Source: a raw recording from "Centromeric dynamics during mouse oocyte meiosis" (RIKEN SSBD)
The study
Confocal time-lapses of mouse oocytes in meiosis, concerning SUMO, PIAS ligases, Sgo2 and PP2A at centromeres, and centromeric cohesion.

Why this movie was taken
It is one of several recordings of oocytes expressing dominant-negative PIAS tethered to kinetochores, mNeonGreen-PIAS(dn)-Rec8f-CENP-C. By its name, the linker here is a cleavable Rec8 fragment; companion movies use a non-cleavable one, Rec8f(nc), apparently for comparison. Left panel: fluorescence, a maximum projection of 10 planes 2.6 µm apart; green is mNeonGreen on the fusion, magenta is H2B-mCherry (chromosomes). Right panel: transmitted light, middle plane only. 161 frames about 5.86 min apart, 0 to 937.1 min; 0.119 µm per pixel, 30 µm field. The stage at the first frame and any treatment times are not recorded. Field jumps are probably the microscope re-centring. Images are smoothed, gamma 0.8, with fixed contrast per channel, so a weak channel can show mostly background; bleaching is uncorrected. Projection hides depth. One frame is missing and black. The movie was not chosen for what it shows and may be uneventful.

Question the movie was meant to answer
In an oocyte with this cleavable fusion, how do the chromosomes behave over time, and when and where, if at all, is the green signal visible?

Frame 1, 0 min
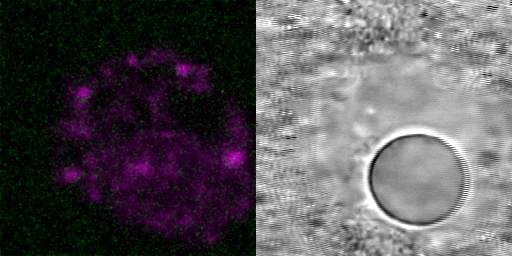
The oocyte is still in prophase I, with its nucleus, the germinal vesicle, intact: a smooth, clear nucleoplasm excludes the granular cytoplasm and holds one large, round nucleolus about 11 µm across. One frame cannot show whether it is still arrested or already released to mature. H2B-mCherry shows decondensed chromatin spread through the nucleus, with a few brighter clumps, mostly near its edge, that are probably chromocentres, clusters of pericentromeric heterochromatin. No compact chromatin ring around the nucleolus stands out, although the projection could blur one.

When an oocyte resumes meiosis, Cdk1 activity rises, the envelope breaks down, and the homologue pairs (20 bivalents in mouse) condense and align on a spindle. At anaphase I, separase cuts Rec8 cohesin along the chromosome arms, so homologues part, while Sgo2-PP2A protects centromeric Rec8 and keeps sister chromatids joined until meiosis II.

Here, CENP-C should bring dominant-negative PIAS to centromeres and disturb local SUMO ligation. The Rec8 linker should let separase release it, unless centromeric protection extends to the linker, so the fusion may also report cleavage there. For now mNeonGreen gives only scattered speckle, with no centromeric foci; the fusion may be too scarce or too dispersed to detect, so its absence cannot be concluded.

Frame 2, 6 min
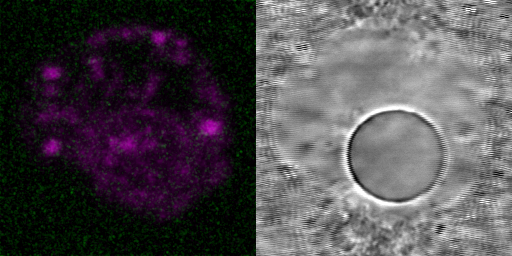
The oocyte stays in prophase I. The germinal vesicle is still intact, and its outline is now more complete in view: a clear nucleus roughly 24 to 27 µm across, with the granular cytoplasm excluded and the nucleolus unchanged in size. H2B-mCherry shows no condensation into bivalents.

The nucleolus and chromatin moved together by roughly 3 to 4 µm, mostly a re-centring of the field. Beyond that, the chromocentres shifted by up to about 1 µm relative to the nucleolus while largely keeping their arrangement. This could be a slight turn of the nucleus, perhaps from the actin-driven cytoplasmic agitation known in mouse oocytes, or local chromatin motion; two frames cannot separate these.

Diffuse chromatin overlaps the nucleolus and extends past it, but the projection cannot show whether it wraps the nucleolus. mNeonGreen still forms no centromeric foci; its speckle also covers the cytoplasm, as expected of background.

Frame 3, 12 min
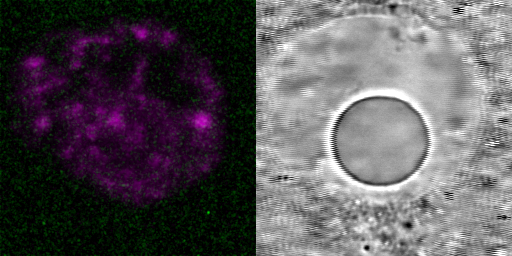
The oocyte is still in prophase I: its germinal vesicle is intact, with an envelope edge now sharper and nearly continuous around the clear nucleoplasm. The nucleolus keeps its size and smooth surface, whereas it would be expected to dissolve as meiosis resumes.

The chromocentres moved unevenly relative to the nucleolus, by about 0.5 to 1.5 µm. The two nearest one side of the nucleus came roughly 1.5 to 2 µm closer in projection, while the brightest one, on the opposite side, kept its place near the edge. A rigid in-plane turn cannot explain this; a tilt of the nucleus out of the plane, local chromatin motion, or both could. Actin-driven stirring remains a plausible but untested cause.

H2B-mCherry looks slightly more clumped and strand-like, but that is too little to call condensation, and no bivalents are distinct. mNeonGreen still marks no centromeres: its brightest specks are isolated and lie off the chromatin.

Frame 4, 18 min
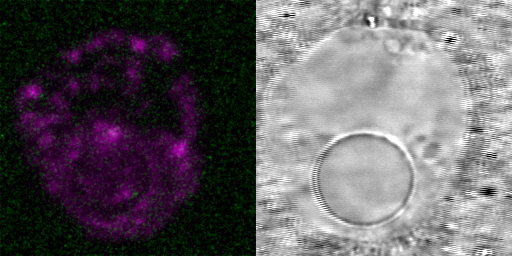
The oocyte remains in prophase I, but its germinal vesicle has changed shape or tilted. In projection the chromatin-filled area went from slightly wider than tall to taller than wide, by roughly 3 µm each way, and the mid-plane envelope is now flattened at one end. The nucleolus moved about 3 µm farther from the chromocentres at that end, while the brightest chromocentre shifted only about 1.5 µm relative to it. Re-centring cannot cause such unequal movements. Cytoplasmic forces, probably from actin, could deform or tilt a compliant nucleus; envelope loosening before breakdown is possible, but the nucleolus stays sharp and about 11 µm across.

H2B-mCherry is now brightest in a rim at the nucleolar edge, about 1.3 times the signal over the nucleolus, where it had been flat before; chromatin probably wraps at least part of the nucleolus. It also leaves wider empty gaps between clumps and a peripheral strand. Both could be early condensation or simply a new viewing angle; no bivalents are resolved. mNeonGreen faintly overlaps one chromocentre at the nucleolar rim, but a single spot near the noise level is not yet evidence of centromere loading.

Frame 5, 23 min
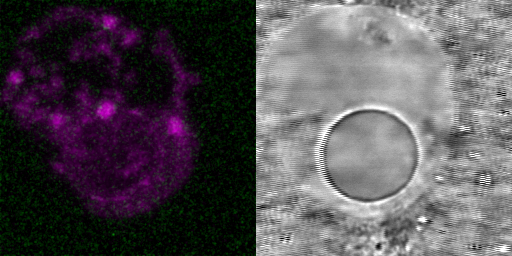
The oocyte is still in prophase I, but its germinal vesicle is deforming strongly. The H2B-mCherry outline is now two-lobed: a broad lobe of chromatin narrows at a notch on one side into a lobe around the nucleolus. If the chromocentres are matched correctly, those in the broad lobe slid about 3 to 5 µm sideways relative to the nucleolus, and the two beside it only about 1 µm. Displacement grows with distance from the nucleolus, as in a shear; an in-plane turn alone fits poorly, though tilt may contribute.

The end of the envelope that was flattened is smoothly domed again, so that deformation was reversible. Actin-driven cytoplasmic forces pushing on a soft nucleus would do this, but so could the same forces acting on a lamina already loosening ahead of breakdown. The nucleolus remains sharp and about 11 µm across.

The chromatin rim at the nucleolar edge is clearer, now roughly 1.5 to 2 times the signal over the nucleolus, as if chromatin were gathering there and between the chromocentres. The chromocentre at the nucleolar rim looks rounder and more compact, which could be clustering or a better view; no bivalents are resolved. Its faint mNeonGreen overlap did not recur as a distinct focus, so the earlier spot was probably noise.

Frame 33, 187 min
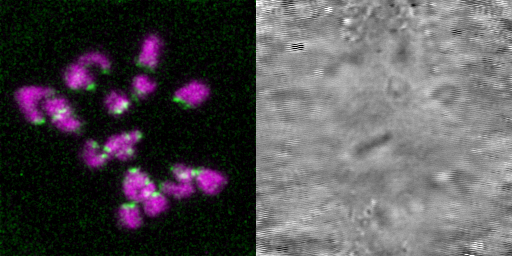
The oocyte has resumed meiosis and is in prometaphase I. The nucleolus still had a clear outline at 35 min and was gone at 41 min, with granules crowding a ragged nuclear border, so the envelope broke down at about 38 min. The chromatin then drew inward, from about 23 µm across to about 17 µm by 47 to 59 min, and condensed into separate compact bodies, probably bivalents, though overlap prevents a count of 20.

mNeonGreen foci first stand out at 47 min and brighten over the next half hour. They lie often two per body and at the tips of curved bivalents, where mouse telocentric chromosomes carry their centromeres. A weaker haze along the chromosomes faded by about half between 76 and 187 min, while the foci dimmed only by about a seventh, so the centromeric pool looks more firmly held, although out-of-focus light and bleaching contribute. The fusion is probably held by CENP-C with its Rec8 linker uncut, as expected before separase activation. This does not show that SUMO ligation is inhibited.

The bivalents spread apart again from about 76 to 105 min and remain scattered across about 24 by 21 µm, without a plate. Several are bent with both foci on one side, suggesting weak or absent bipolar tension, although projection can mimic this. Early spindle assembly or a fusion effect could explain the scatter.

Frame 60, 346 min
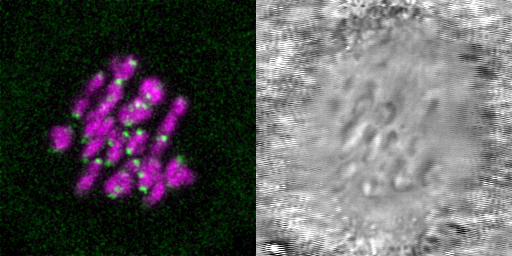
The bivalents have come under bipolar pull and now lie nearly parallel, so the oocyte is in late prometaphase I. Parallel rows first show at about 240 to 265 min, and the chromosome mass has drawn in from about 24 by 21 µm to 16 by 16 µm. A granule-free zone around it probably marks the spindle, which excludes organelles. The clearest bivalent is stretched, with mNeonGreen foci about 5 µm apart along it, as expected when homologous centromeres face opposite poles while arm cohesin still holds the homologues together. The earlier scatter therefore fits early spindle assembly, rather than a lasting failure to attach.

The bivalents do not form one thin plate: they overlap in several rows along their shared axis. Over the last 24 min they slid past one another and tilted slightly without tightening. Congression could be incomplete, perhaps because of the fusion, or a tilted plate could look broad in projection.

The foci persist and the homologues have not parted, so there is no sign of separase releasing the fusion. Their slow fading, by about a seventh since 187 min, is gradual enough to be bleaching.

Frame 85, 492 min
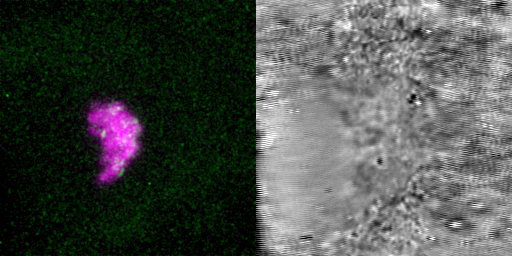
The oocyte has gone through anaphase I, and this is the homologue set left in the egg, packed near one spindle pole. The bivalents gathered further, into a broad plate about 12 by 13 µm with the foci of many rods at their outer tips, and were still joined at 433 min apart from one body leading at the edge of view. By 439 min the homologues had parted into two sets with centres at least 17 µm apart, and at least 20 µm by 445 min. Separase must therefore have cut enough arm cohesin within about 6 min. The partner set then lay across a sharp boundary, probably the cleavage furrow, and left the field after 451 min, presumably into the first polar body; closure of the furrow is not seen.

The egg set contracted into a crescent about 6 by 9 µm whose mNeonGreen foci lie mainly along its convex edge, as if centromeres led poleward with arms trailing. The clear zone on the concave side is probably the remaining spindle midzone.

The foci dropped to under half at 451 min, but H2B-mCherry also dimmed by about a quarter, and both brightened again. By 474 to 492 min the foci average about four-fifths of their brightness just before anaphase. Crowding may inflate this, but much fusion survived, as centromeric Sgo2-PP2A protection would predict, and bulk release by separase is not evident.

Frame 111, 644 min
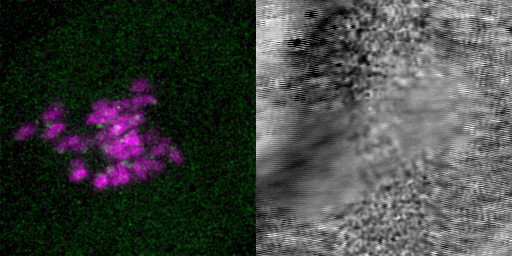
The egg has entered meiosis II without decondensing its chromosomes into a visible nucleus. The set stayed packed until about 515 min, lengthened into a bar about 15 µm long at 533 min, and broke up into separate condensed bodies by 545 to 562 min, about two hours after anaphase I. Most are smaller than the stretched bivalents of meiosis I, as expected once homologues have parted. At about 551 to 574 min a diffuse chromatin body showed beyond the dark edge of the egg, probably the partner set in the first polar body.

The chromosomes form no plate. They spread over about 20 by 13 µm along an elongated clear zone, probably the spindle, and many rods lie parallel to its long axis, so microtubules are probably pulling on them. In normal mouse eggs congression is complete about 150 min after anaphase I onset (PMC6680117); here about 205 min have passed and several outlying bodies still shift by microns between frames. Some could be single chromatids that lost centromeric cohesion and cannot biorient, as failed Sgo2-PP2A protection would predict, but slow congression remains possible, because projection and overlap prevent counting or pairing.

The foci dimmed by about a third as the mass unpacked, but H2B-mCherry thinned in step, so this need not be release. Faint foci remain on some bodies; newly made protein could contribute.

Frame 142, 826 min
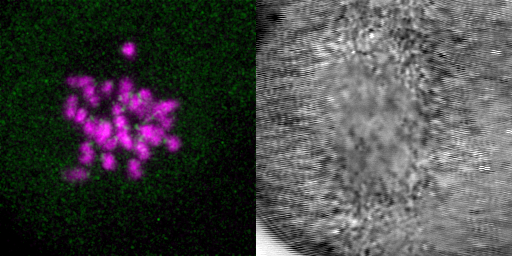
The egg remains in a condensed state without a stable metaphase II plate, and its chromosomes have not split into two sets. They nevertheless came close to aligning: between about 685 and 720 min most gathered into a band about 14 by 10 µm across the elongated clear zone, probably the spindle. The band did not hold. From about 705 to 765 min a few bodies lay 5 to 10 µm beyond it along the spindle, and by about 770 min they had rejoined a looser, rounded cluster of about 14 by 12 µm. A tilted plate could look like this, but one small body has sat 2 to 2.5 µm clear of the rest since 814 min. Normal mouse eggs align within about 150 min of anaphase I onset (PMC6680117), and over six hours have now passed, so slow congression is unlikely; spindle forces still move the chromosomes but do not balance.

Lone chromatids, which cannot biorient, could make such excursions after failed centromeric protection, as could sister pairs with wrongly attached kinetochores. Bodies outnumber the 20 sister pairs expected only if every visible lump is counted, and many are doublets, as the two arms of one joined pair would look. The isolated body is about as large as other separable bodies, not clearly half their size, so the movie does not settle this.

Faint mNeonGreen foci persist on or beside several bodies, so fusion loss is still incomplete.

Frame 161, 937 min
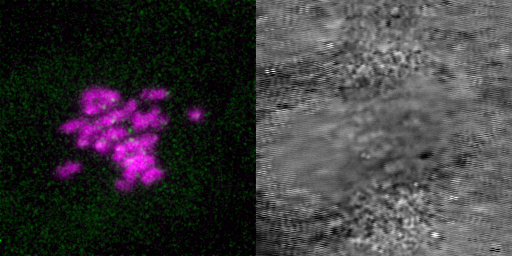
The egg ends the recording still condensed and without a lasting metaphase II plate, about 500 min after anaphase I, but its chromosomes are more ordered than at 826 min. The clear zone turned between about 826 and 880 min and now runs across its former direction, so the spindle probably turned. One body lay 5 to 7 µm outside the group at 855 to 873 min and rejoined it by about 885 min. By 896 to 908 min most chromosomes formed a band about 14 by 9 µm across the spindle, the nearest approach to a plate in this period, before loosening again.

Now many rods lie parallel to the spindle axis and to faint streaks, probably microtubule bundles. They overlap in a patch about 13 µm long along the axis, so spindle forces orient the rods without centring them all, as expected if some are lone chromatids or wrongly attached pairs.

One small body sits toward one pole and a rod toward the other. The gap between the small body and its nearest neighbour closed from about 3 to under 1 µm, then reopened. This weakens steady poleward drift and suggests changing attachments, although projection contributes. No two sets separate, but unfertilised eggs normally arrest at metaphase II, so the missing plate is the more telling defect.

Faint mNeonGreen foci persist, one at a pole-facing rod tip: some fusion remains at centromeres.

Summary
The oocyte began in prophase I with an intact germinal vesicle, which deformed softly (0–23 min). The envelope broke down and the nucleolus vanished at about 38 min, chromatin collapsed inward, and bivalents carrying centromeric mNeonGreen had condensed by about 60–75 min. They scattered by 105 min, lay in parallel rows from about 240–265 min and were stretched and co-aligned by 346 min, consistent with arm cohesin resisting opposed pulls on homologous centromeres.

Anaphase I came between 433 and 439 min. Two sets were then visible, with centres at least 17 µm apart; the partner set passed beyond a boundary, probably the cleavage furrow, and left the field, presumably in the first polar body. The egg set packed into a crescent, with centromeres on its poleward edge, until about 515 min and separated into condensed chromosomes by 545–562 min without forming a nucleus.

In meiosis II the chromosomes never held a plate. They gathered into a band across the spindle at about 685–720 and 896–908 min, but single bodies strayed up to 10 µm away and returned. Some may be lone chromatids; overlap and paired arms prevent proof.

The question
MNeonGreen shows no convincing foci before envelope breakdown. Foci first appear at 47 min, are brightest at about 75–165 min and fade slowly before anaphase I. They dip to under half at 451 min, when H2B-mCherry also dims, recover to about four-fifths or more while the chromosomes are packed, then stay faint but present to 937 min.

This does not show separase cutting most of the linker. In two companion oocytes with the non-cleavable linker the foci show the same dip, recovery and later fading, so depth, packing and bleaching can explain much of it. A partial cut, with Sgo2-PP2A sparing the rest, is possible but not resolved. Homologues parted on time in both kinds of oocyte, and one companion with the cleavable linker formed a compact meiosis II plate, so the missing plate here is not an inevitable result of the fusion. No oocyte without the fusion was available.

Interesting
1. mNeonGreen foci appear within about 10 min of nuclear breakdown, although CENP-C is already at work at prophase centromeres in fly oocytes (PMC10721191). New translation, released binding or condensation concentrating the signal could explain this. The timing is secure, the cause unknown. Test: hold oocytes in prophase with a phosphodiesterase inhibitor and compare focal and total fluorescence.

2. The germinal vesicle sheared and recovered at 18–23 min, about 15–20 min before breakdown, while a chromatin rim emerged around the nucleolus. In cultured cells nuclear shape fluctuations grow inward with chromatin condensation as breakdown nears (PMC10338514); actin pushing could also do it. Deformation is likely real, though tilt contributes; its link to breakdown is a guess. Test: full-depth imaging with a lamin marker, with and without actin or Cdk1 inhibition.

3. In meiosis II bodies travel 5–10 µm poleward and come back for hours, whereas normal eggs finish congression about 150 min after anaphase I onset (PMC6680117). Lone chromatids or mis-attached pairs switching attachments could do this. Confidence is good for the movement, low for the cause. Test: chromosome spreads with centromere counts, plus labelled kinetochores and microtubules.

